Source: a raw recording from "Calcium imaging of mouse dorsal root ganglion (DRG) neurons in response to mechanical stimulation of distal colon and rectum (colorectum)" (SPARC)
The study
Colorectum, spinal nerves and T12 to S1 DRGs were removed together and superfused with Krebs solution at 32–34°C. The colorectum was distended, sheared by fluid flow, then given chemicals, to learn which afferents respond to which stimuli and where their cell bodies lie.

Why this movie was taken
It is one of many recordings covering ganglia, mice and stimuli, not chosen for what it shows. It films the live L6 DRG of a male mouse (14.8 weeks, saline group), still connected to the colorectum. VGLUT2 sensory neurons express GCaMP6f (brighter when calcium rises). The stimulus, inferred from the file name, is probably graded distension (15 to 60 mmHg); onset times are not recorded. Top: widefield fluorescence, reduced in size. Bottom: same field, aligned, each spot's rise over baseline relative to its surroundings (black none, white 4%), lightly smoothed; it hides whole-field changes, and focus shifts, movement or debris can light it up. Rings or crescents are probably dust. 175 frames, about 0–35 s (timed from other recordings); one frame in 12 kept, so brief events may be missed. Scale unknown. Few DRG neurons serve the colon.

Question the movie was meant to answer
Do any neurons in this ganglion change their calcium signal during the recording, and if so, which, when and for how long?

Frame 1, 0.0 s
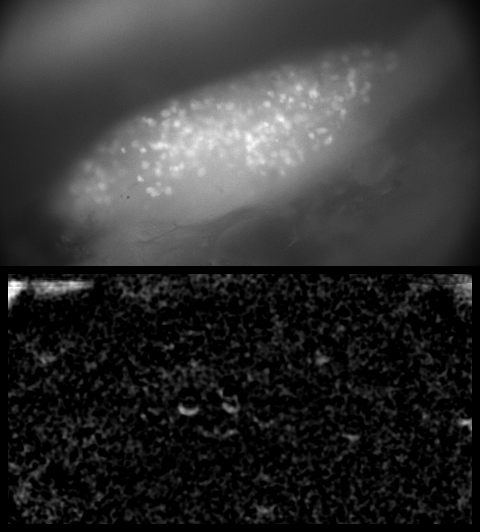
The L6 dorsal root ganglion holds the cell bodies of sensory neurons whose peripheral axons run through the spinal nerve to their targets, here still including the colorectum, and whose central axons normally enter the spinal cord. Stretch of the gut wall opens mechanically gated channels in afferent endings and triggers action potentials. As spikes reach the soma, voltage-gated calcium channels open and GCaMP6f brightens, typically within a fraction of a second, then fades as calcium is pumped out or sequestered. The probable graded distension therefore asks which somata serve stretch-sensitive endings and at what pressure each is recruited. Only a few should answer, since most L6 neurons innervate other tissues such as skin and muscle.

At this moment the ganglion appears to be at rest. Many round VGLUT2-lineage somata crowd its elongated body, but their differing brightness probably reflects indicator level, depth and resting calcium, so a bright cell is not necessarily a firing one. No soma stands out convincingly as a compact rise over baseline. The two crescents within the ganglion's area are probably dust displaced by image alignment, and the strong signal at the field's corner lies outside the ganglion. Slow calcium shifts shared by all the neurons would be hidden here.

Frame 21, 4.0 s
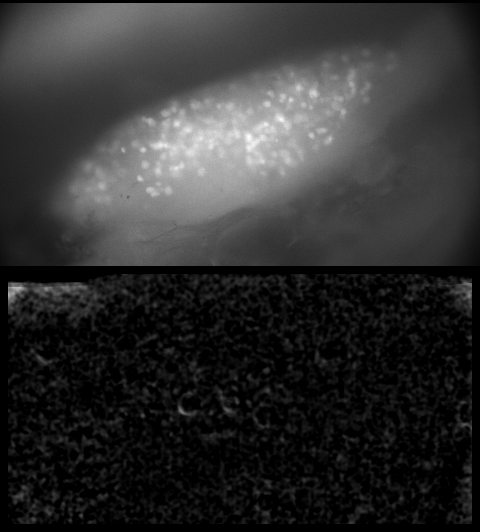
No neuron in the ganglion shows a convincing calcium response during these four seconds. The somata keep their relative brightness, and none produces a compact, cell-sized rise that outlasts the background flicker. Any colonic afferents here are therefore either silent or firing too little to load the soma with detectable calcium. For most of the interval distension has probably not begun, so silence is expected; responding cells may also lie deeper than the focal plane, and a short burst could fall between the sampled frames.

The one clear change is mechanical. The ganglion rests in one place until about 3.4 s, then moves by roughly a third of a soma's width by 4.0 s, while the dust crescents weaken together and the cells stay the same. A pull through the attached nerve as the gut fills would do this, as would perfusion or handling. Published distension in this kind of preparation uses 5-s pressure steps (PMC6513768), so a hold of about that length would mark this shift as stimulus onset.

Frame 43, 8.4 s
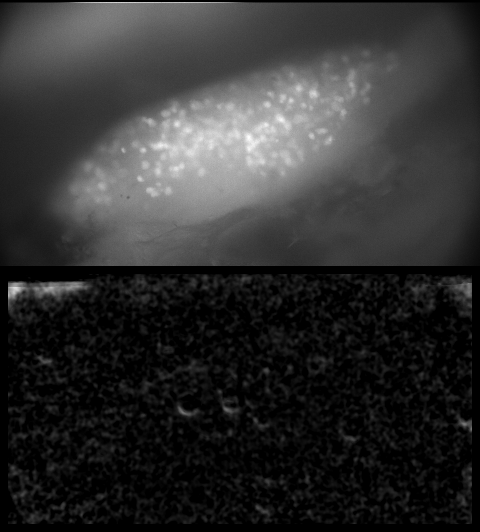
The L6 ganglion has been pulled away from rest and let go, probably by a first distension step, and one source at its tapered end brightens while it is held. The tissue leaves its starting position at about 3.5 s, holds roughly half a soma's width away, and is swinging back by 8.2 to 8.4 s. A hold of just under 5 s fits the published 5-s pressure steps (PMC6513768), though no pressure trace confirms it.

The bright source is a compact patch at the blurred margin. It builds over about 4 to 5 s, reaches roughly 1.5% above its surroundings, and fades with the release. It is about twice as wide as a focused soma, as an out-of-focus one would be, and no neighbouring soma changes with it. In a separate shear-flow recording of this ganglion the same place brightens for several seconds while the tissue is still, so it probably contains a colorectal afferent. Displacement or focus could still contribute here. The resolved VGLUT2-lineage somata keep their relative brightness.

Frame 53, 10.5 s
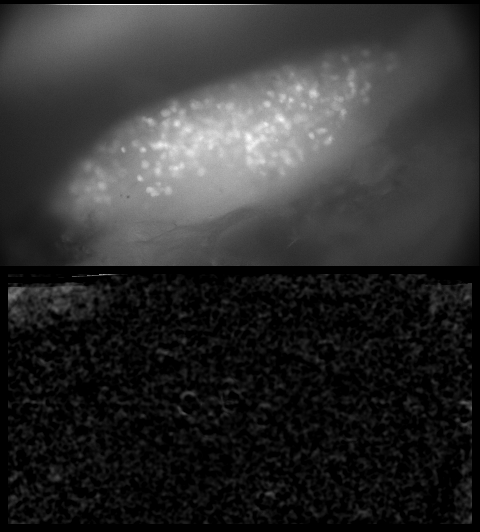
The L6 ganglion returns close to rest and is then pulled away again, so the system has probably passed from one distension step through a short pause into the next. It stays near its starting position from about 8.6 to 9.9 s, where the dust crescents look as they did at the start, and leaves by 10.1 to 10.5 s, when they open into a thin ring and the off-ganglion corner dims.

The patch at the tapered end is lost in the flicker through the pause. A colorectal afferent falling silent as gut wall tension drops would do this, since GCaMP6f can clear within a second or so, but so would a focus effect that ends with the displacement. It is only just beginning to return at 10.5 s. The resolved VGLUT2-lineage somata keep their relative brightness.

The second departure comes about 6.5 s after the first. A 5-s hold plus a brief pause would give this interval, so stepped distension is now likelier than spontaneous contraction, although a pump cycle could also repeat.

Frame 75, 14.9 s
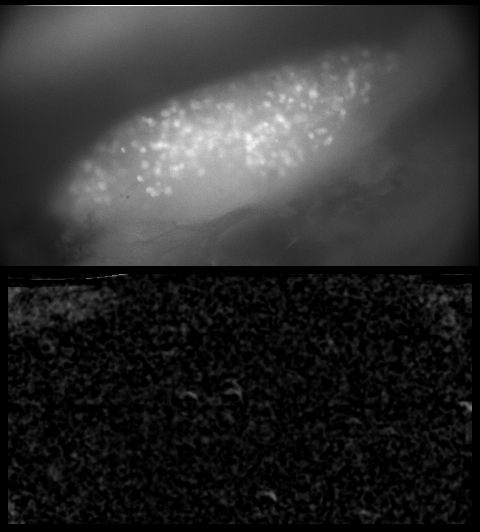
The L6 ganglion is held away from rest for a second bout, and the source at its tapered end brightens again and then weakens while the tissue stays displaced. The patch is clear by about 11 s, at roughly 1.5% over its surroundings, and loses around a quarter of that in the later part of the hold. Meanwhile the displacement does not fall, and the tapered end grows slightly sharper.

A focus or edge effect should hold or grow with that displacement. A rise that declines during a steady stretch looks more like adaptation, which is common in stretch-sensitive afferents, so an out-of-focus colorectal neuron is the better explanation. The decline is small and near the noise, and the source is too blurred to resolve as one cell.

The hold runs from about 10.3 to 14.9 s, with a displacement similar to the first, again close to a 5-s pressure step. The resolved VGLUT2-lineage somata keep their relative brightness, so other afferents in focus are silent, weakly active or serve other tissues.

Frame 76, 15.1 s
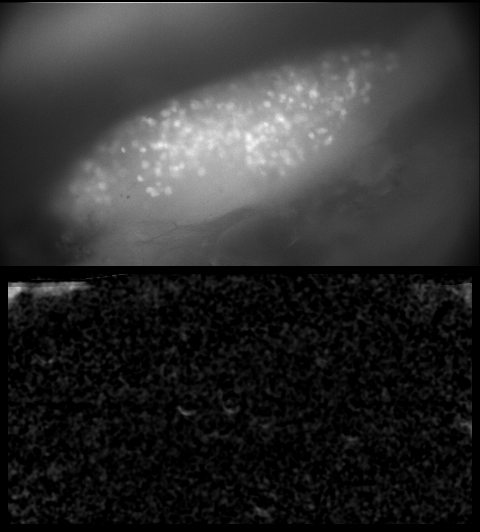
The L6 ganglion is released from its second displaced hold. In about 0.2 s the tissue covers most of the way back toward rest: the dust crescents flip to the opposite side of their rings, the orientation they had at the start, and the off-ganglion corner brightens with them. The hold lasted just under 5 s, so this is probably the end of a pressure step, with the colorectum emptying and tension on the nerve falling.

No neuron answers with a new calcium rise. The patch at the tapered end had already weakened before the release and shows no clear gain. Its afferent, if that is what it is, would be expected to fall silent now, but 0.2 s is too short to follow GCaMP6f decay. The resolved VGLUT2-lineage somata keep their relative brightness.

The speed is too great for relaxing colonic smooth muscle, which usually takes seconds, and suits a valve releasing fluid pressure or elastic recoil of the nerve.

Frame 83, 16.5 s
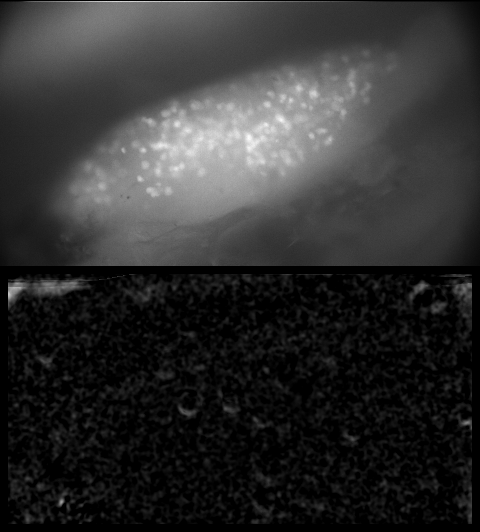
The L6 ganglion finishes its return and sits at rest, and no neuron in focus shows a calcium response. The remaining shift is over by about 15.5 s and the tissue is steady until 16.5 s, close to its position at the start and in the earlier pause. The strengthened dust crescents therefore mark rest, not a displaced hold. The new specks at 16.5 s lie over debris beside the ganglion and in tissue past its end.

The patch at the tapered end sinks into the flicker within about a second of the release, as it did in the previous pause. This is expected if a stretch-sensitive colorectal afferent stops firing when the gut empties and calcium leaves its soma, although the end of a focus shift would look much the same.

A faint patch near somata on the upper margin barely exceeds the flicker and is not a response. The resolved VGLUT2-lineage somata keep their relative brightness. If distension has ended, this silence tests spontaneous activity, not recruitment.

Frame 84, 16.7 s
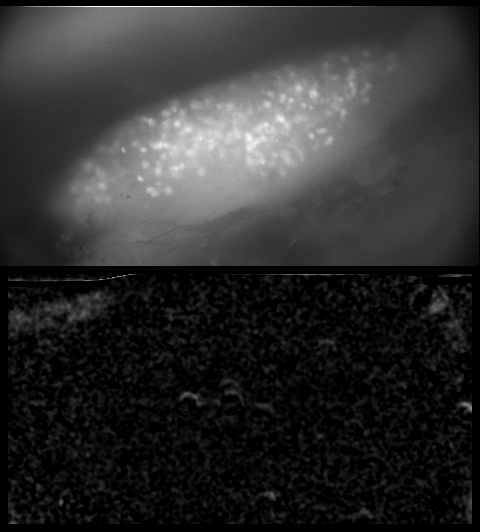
The L6 ganglion is pulled away from rest for the third time, probably as a further distension step begins. Within 0.2 s the dust crescents flip to the opposite side of their rings, and the off-ganglion corner signal spreads into a diffuse band over blurred tissue. The tissue moves more than half a soma's width at once, already slightly beyond its two earlier holds, so the pull may be stronger.

No neuron has yet gained a clear calcium signal. This is too early to judge recruitment: spikes must reach the soma and raise calcium enough to show, and 0.2 s gives little time for firing to accumulate. The patch at the tapered end is not yet distinct.

The small arc among somata near that end is shaped and oriented like the other dust crescents, so it is probably not a firing cell. The resolved VGLUT2-lineage somata keep their relative brightness. The departure comes about 6.5 s after the second, which continues the regular spacing expected of a timed stimulus.

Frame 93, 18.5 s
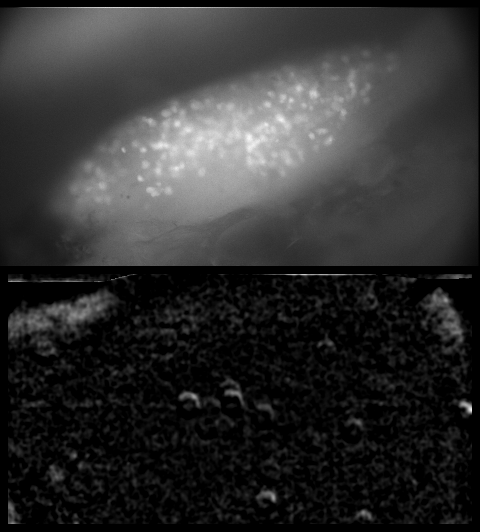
The L6 ganglion is held away from rest, further than in its first two bouts, and the source at its tapered end brightens for the third time. The blurred marginal patch builds over about a second and reaches close to 2% above its surroundings. This repeats its behaviour in both earlier holds, so a stretch-sensitive colorectal afferent lying out of focus is a reasonable explanation. A stronger pull would recruit more firing, but would also shift focus more.

A small, faint spot beside a dim soma at the same end also appears at about 16.9 s and persists to 18.5 s. It is smaller than a soma and comes on with the movement, while somata around it become slightly sharper, so it probably marks a cell or edge tilting into focus.

The other VGLUT2-lineage somata keep their relative brightness. The displacement grows slightly during the hold. Increasing displacement in successive, evenly timed bouts is what graded distension transmitted through the nerve would produce, although the pressure itself is not recorded.

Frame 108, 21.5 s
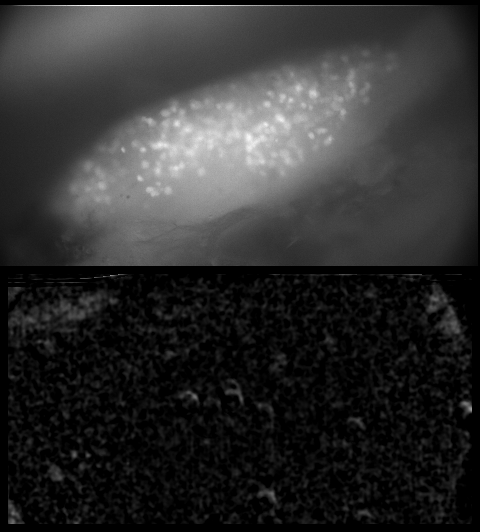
The L6 ganglion completes a hold of just under 5 s and begins its release at 21.5 s, and the source at the tapered end stays bright throughout. The blurred marginal patch remains about 2% above its surroundings with no clear decline, unlike its fading in the second bout. Sustained discharge at higher gut pressure could do this in a muscular afferent, though the steadily increasing displacement could also hide some adaptation.

The small spot by the dim soma strengthens gradually between 16.9 and 20.9 s, together with the displacement and with the sharpness of nearby somata. It weakens at 21.5 s as soon as the tissue moves. That close coupling favours focus or tilt over firing, and sets the spot apart from the broader patch.

The dust crescents hold their orientation, then weaken together with the release. The timing matches a 5-s pressure step better than a colonic contraction, which would usually build and relax more slowly. The other VGLUT2-lineage somata keep their relative brightness.

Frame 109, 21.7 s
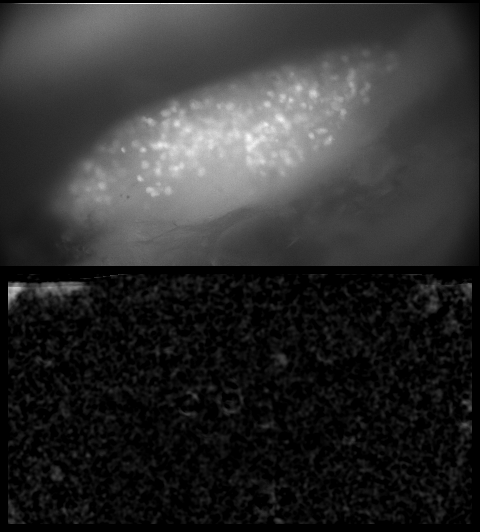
The L6 ganglion is recoiling toward rest at the end of its third hold, and the two kinds of signal at its tapered end part company. Within 0.2 s the dust crescents collapse into thin, nearly closed rings. Both small spots by the dim soma sink with them, as expected if they came from focus or tilt.

The blurred marginal patch does not. It keeps well over half of its rise although most of the displacement has gone. Somatic calcium should clear more slowly than the tissue moves, so this lag supports an out-of-focus neuron that was firing while the gut was stretched. One frame is noisy, and a slower focus recovery at the very edge is not excluded.

A faint patch near somata toward the upper margin, already hinted at 21.5 s, is slightly clearer now, but it must persist before it means anything. The other VGLUT2-lineage somata keep their relative brightness. The fast recoil suits release of fluid pressure better than slow muscle relaxation.

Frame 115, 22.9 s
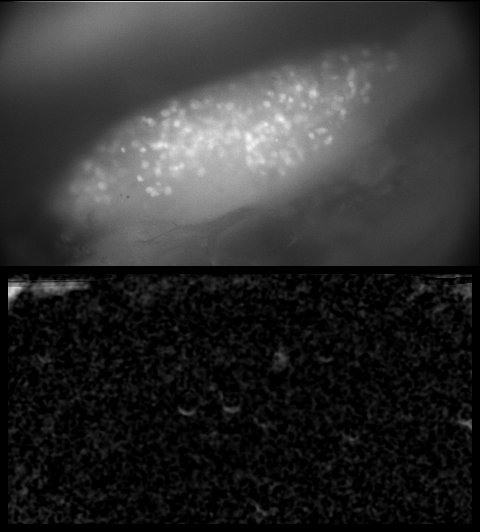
The L6 ganglion settles back at rest between its third and next pull, and the stretch-linked source at its tapered end goes quiet. The blurred marginal patch fades over about half a second after the release and is lost in the flicker by about 22.1 s, later than the movement itself. That fits calcium clearing from a neuron that has stopped firing. The dust crescents are again in their resting orientation, steady until 22.9 s.

A different candidate appears on release. The faint patch near somata toward the upper margin stays in one place on the tissue from 21.7 to 22.9 s, roughly 0.7% above its surroundings. The three earlier rest periods show nothing there in nearly the same tissue position, so position alone does not explain it. It could be a modest calcium rise in an out-of-focus neuron, perhaps discharge after stretch, but it is weak, ragged and matches no brightening of a resolved cell. Debris settling on the ganglion is also possible. The other VGLUT2-lineage somata keep their relative brightness.

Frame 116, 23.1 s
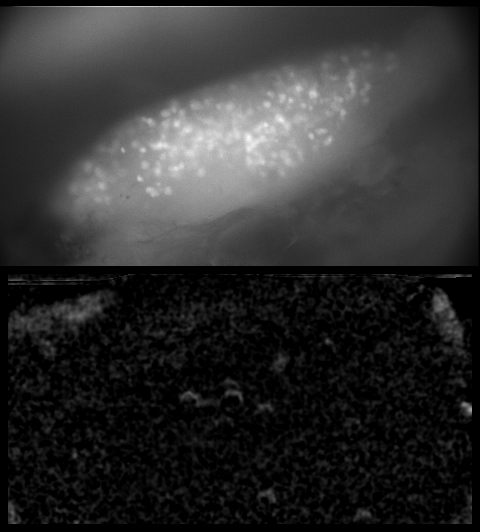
The L6 ganglion is pulled away from rest for the fourth time, again about 6.5 s after the previous departure, so another distension step has probably begun. Within 0.2 s the dust crescents flip to the opposite side of their rings and diffuse bands brighten over blurred tissue beyond the ganglion, just as at 16.7 s. The regular interval favours a programmed stimulus over chance tugs or spontaneous contractions.

No resolved neuron clearly brightens, and 0.2 s is too early for firing at the new pressure to load the soma with much calcium. The source at the tapered end is only starting to emerge.

The faint patch near somata toward the upper margin stays almost in place on the aligned tissue, so it belongs to the ganglion or to something resting on it, not to dust in the optics. It is a little dimmer and still ragged, and one step cannot separate calcium decay from defocus. The new short arc among the central somata flips with the dust and is probably dust too.

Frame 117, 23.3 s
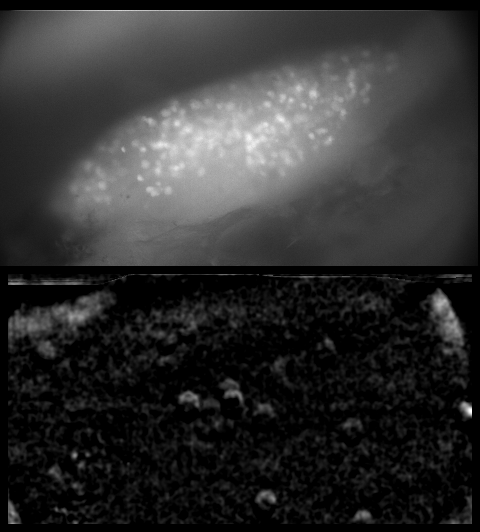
The L6 ganglion is pulled further than in any earlier bout, now more than a soma's width from rest, and signal rises quickly at its tapered end. The increase over the three previous holds is what a higher gut pressure transmitted through the nerve would produce.

Two signals grow there together. The blurred marginal patch, which brightened in each earlier hold, is already well up, consistent with renewed firing of an out-of-focus colorectal afferent. The small spot by the dim soma returns with specks beside it, and these follow the movement almost immediately, while the nearby somata sharpen. They are therefore better explained by tilt bringing that end into focus. Because both rise within a few tenths of a second, this moment alone cannot separate firing from movement.

The patch near the upper margin becomes fainter and more ragged as the tissue moves, so its dimming cannot be read as calcium decay. The other VGLUT2-lineage somata keep their relative brightness.

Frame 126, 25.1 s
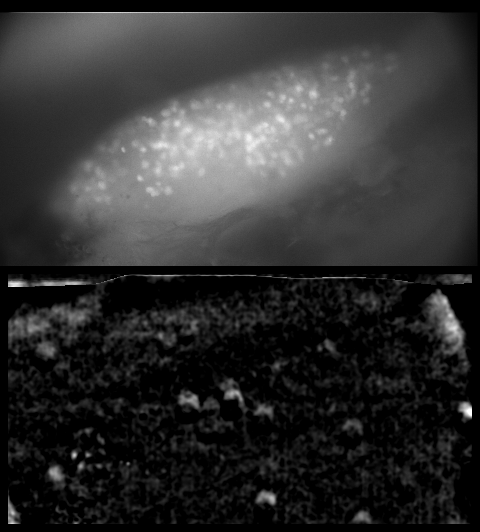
The L6 ganglion is held about one and a half soma widths from rest, and the source at its tapered end reaches its strongest signal so far. The blurred marginal patch climbs over roughly a second to more than 3% above its surroundings and stays there. A colorectal afferent firing harder at a higher pressure would behave this way, although the larger focus change probably adds to it.

The specks beside several neighbouring somata also strengthen and last to 25.1 s. Firing should brighten a focused soma across its cytoplasm, but these marks are smaller than the somata or lie on parts of them. Meanwhile the whole tapered end becomes roughly 10% sharper and the middle of the ganglion softens, so the ganglion is tilting. Tilt explains the specks better than joint recruitment.

The patch toward the upper margin shrinks almost into the flicker. The dust crescents keep their orientation, and most VGLUT2-lineage somata keep their relative brightness. The hold is best read as a further distension step.

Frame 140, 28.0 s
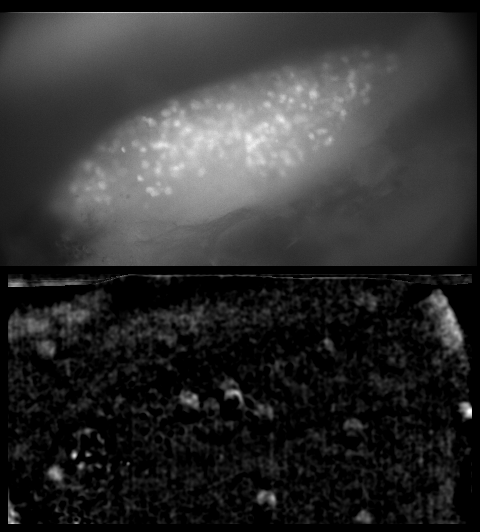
The L6 ganglion stays displaced for a fourth hold of about 5 s since 23.1 s, and the source at its tapered end remains bright to its end. The blurred marginal patch keeps roughly its peak level, nearly twice its rise in the third bout. A sustained signal during steady stretch fits continued firing of one or more colorectal afferents lying out of focus there. A single calcium transient would have faded over these 3 s. The fixed displacement also holds focus constant, however, so the plateau alone does not prove firing.

The specks among neighbouring somata persist and strengthen slightly, as does the sharpness of that end. They mark parts or edges of several cells instead of filling one cell body, so tilt still explains them best.

The patch toward the upper margin is hardly distinguishable from flicker. The other VGLUT2-lineage somata keep their relative brightness, so most neurons in focus ignore this stimulus, as expected when only a few percent of the ganglion serves the colorectum.

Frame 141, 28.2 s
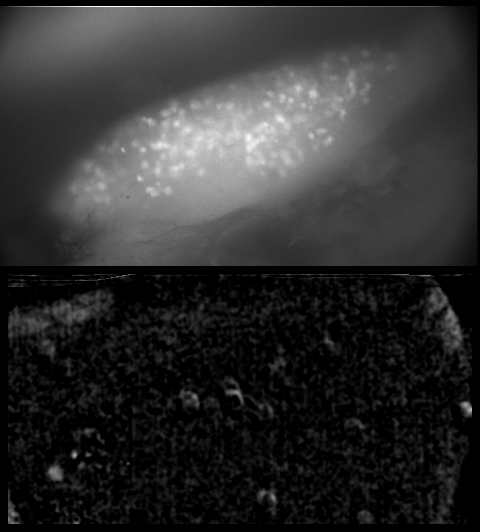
The L6 ganglion is released from its fourth hold, and the source at its tapered end outlasts the movement. Within 0.2 s the tissue covers more than half the distance back to rest, and the dust crescents thin and dim while the off-ganglion corner signal weakens.

The specks among the somata at that end dim over the same step, broadly as the end loses its extra sharpness. This coupling supports tilt over several neurons falling silent together.

The blurred marginal patch barely changes and keeps about four-fifths of its rise. It did much the same in the third release. Calcium leaves a soma more slowly than tissue recoils, so this lag is what an afferent that has just stopped firing should show. A slower recovery of focus at the margin could imitate it, and the following moments will be a better test. The other VGLUT2-lineage somata keep their relative brightness.

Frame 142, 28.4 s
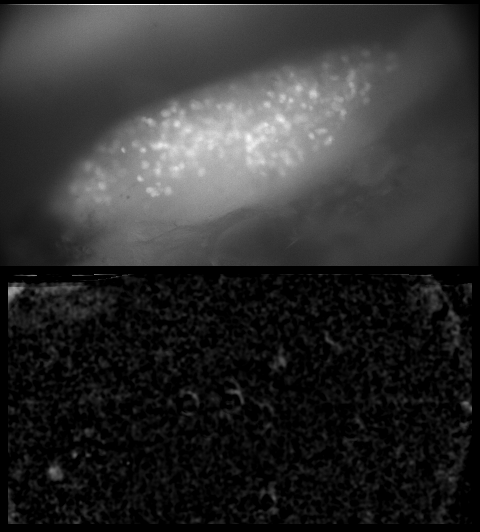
The L6 ganglion has recoiled most of the way to rest, and the signals at its tapered end now differ clearly. The specks by the dim soma and its neighbours have lost about three-quarters of their rise, in step with the displacement and the sharpness of that end, so tilt explains them well.

The blurred marginal patch keeps about half of its rise, roughly twice what position or sharpness would predict. It also lagged in the release at 21.7 s. This favours a real calcium signal decaying in an out-of-focus neuron, probably a stretch-sensitive colorectal afferent switching off as the gut empties. The same spot brightens without displacement in a shear-flow recording of this ganglion, which supports that reading.

A faint, ragged patch near somata toward the upper margin is slightly clearer again where the earlier candidate lay. Weak activity, defocus and settled debris all remain possible there. The other VGLUT2-lineage somata keep their relative brightness.

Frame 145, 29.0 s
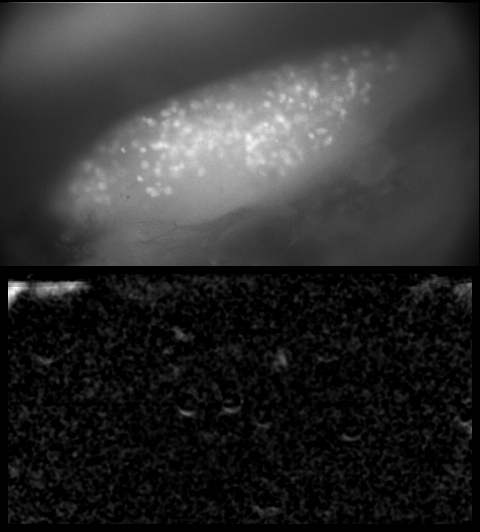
The L6 ganglion settles back at rest and the source at its tapered end fades away. The dust crescents return to their resting orientation by 29.0 s, as in the earlier pauses, though the tissue stops slightly short of its original position.

The blurred marginal patch still holds about two-fifths of its rise at 28.6 s, when the movement is nearly over and the specks have gone, then falls to about a fifth by 29.0 s. A half-time of roughly half a second is plausible for GCaMP6f in a neuron that has stopped firing, and slower than the tissue's own recoil. It therefore looks like the off-phase of a stretch response, although the cell itself is not resolved.

The patch near somata toward the upper margin stays in place and regains its earlier strength. Since it was absent in the first three rests, position alone does not account for it; weak lasting activity or settled debris might. A new ragged patch farther along lies outside the ganglion, so it is not a soma.

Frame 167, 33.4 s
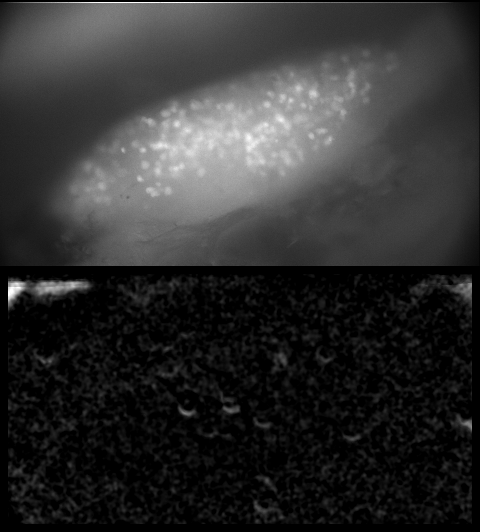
The L6 ganglion rests near its starting position for over 4 s, and no neuron shows a stretch-linked calcium rise. The dust crescents keep their resting orientation and the tissue is nearly still. The source at the tapered end stays dark, as expected if its afferent fires only while the gut is loaded. This pause is much longer than the earlier ones, so distension has probably ended.

The ragged patch outside the ganglion travels steadily toward its upper margin from 29.0 to 30.4 s, then fades by about 31.2 s. A soma would stay fixed on the aligned tissue, so this is probably material drifting in the superfusate.

The other patch, near somata toward the upper margin, stays put at about 0.7% above its surroundings and is only slightly fainter by 33.4 s. It lasts too long for one brief transient and first appeared on the third release, so sustained weak calcium in an out-of-focus neuron or debris settled on the tissue both remain possible. The resolved VGLUT2-lineage somata keep their relative brightness.

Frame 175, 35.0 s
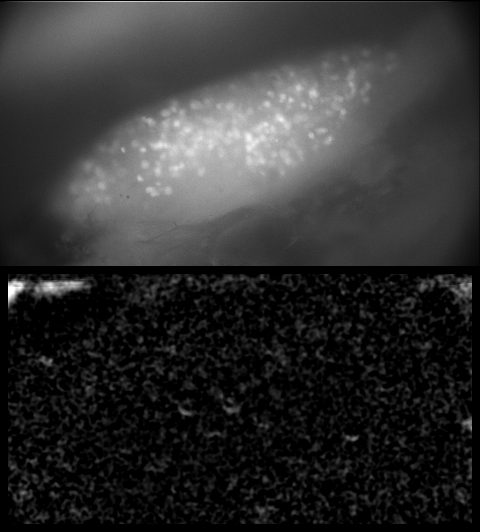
The recording ends with the L6 ganglion at rest and its stretch-linked source quiet. The dust crescents keep their resting orientation, tilting slightly at 34.0 to 34.2 s, and the tissue creeps back toward its original position.

The patch near somata toward the upper margin stays faint through 34.8 s and is lost at 35.0 s. The flicker grows coarser across the whole field in that last frame, so the loss cannot be read as a neuron falling silent.

Over about 35 s the ganglion was displaced four times for about 5 s each, probably by four rising distension steps. One blurred, compact source at the tapered end brightened in all four and faded after each. It is probably an out-of-focus colorectal afferent, with some contribution from focus. The resolved VGLUT2-lineage somata keep their relative brightness, and the ganglion as a whole dims only by about 2%, as bleaching would cause, so there was no shared rise. Deep cells and brief events could still have been missed.

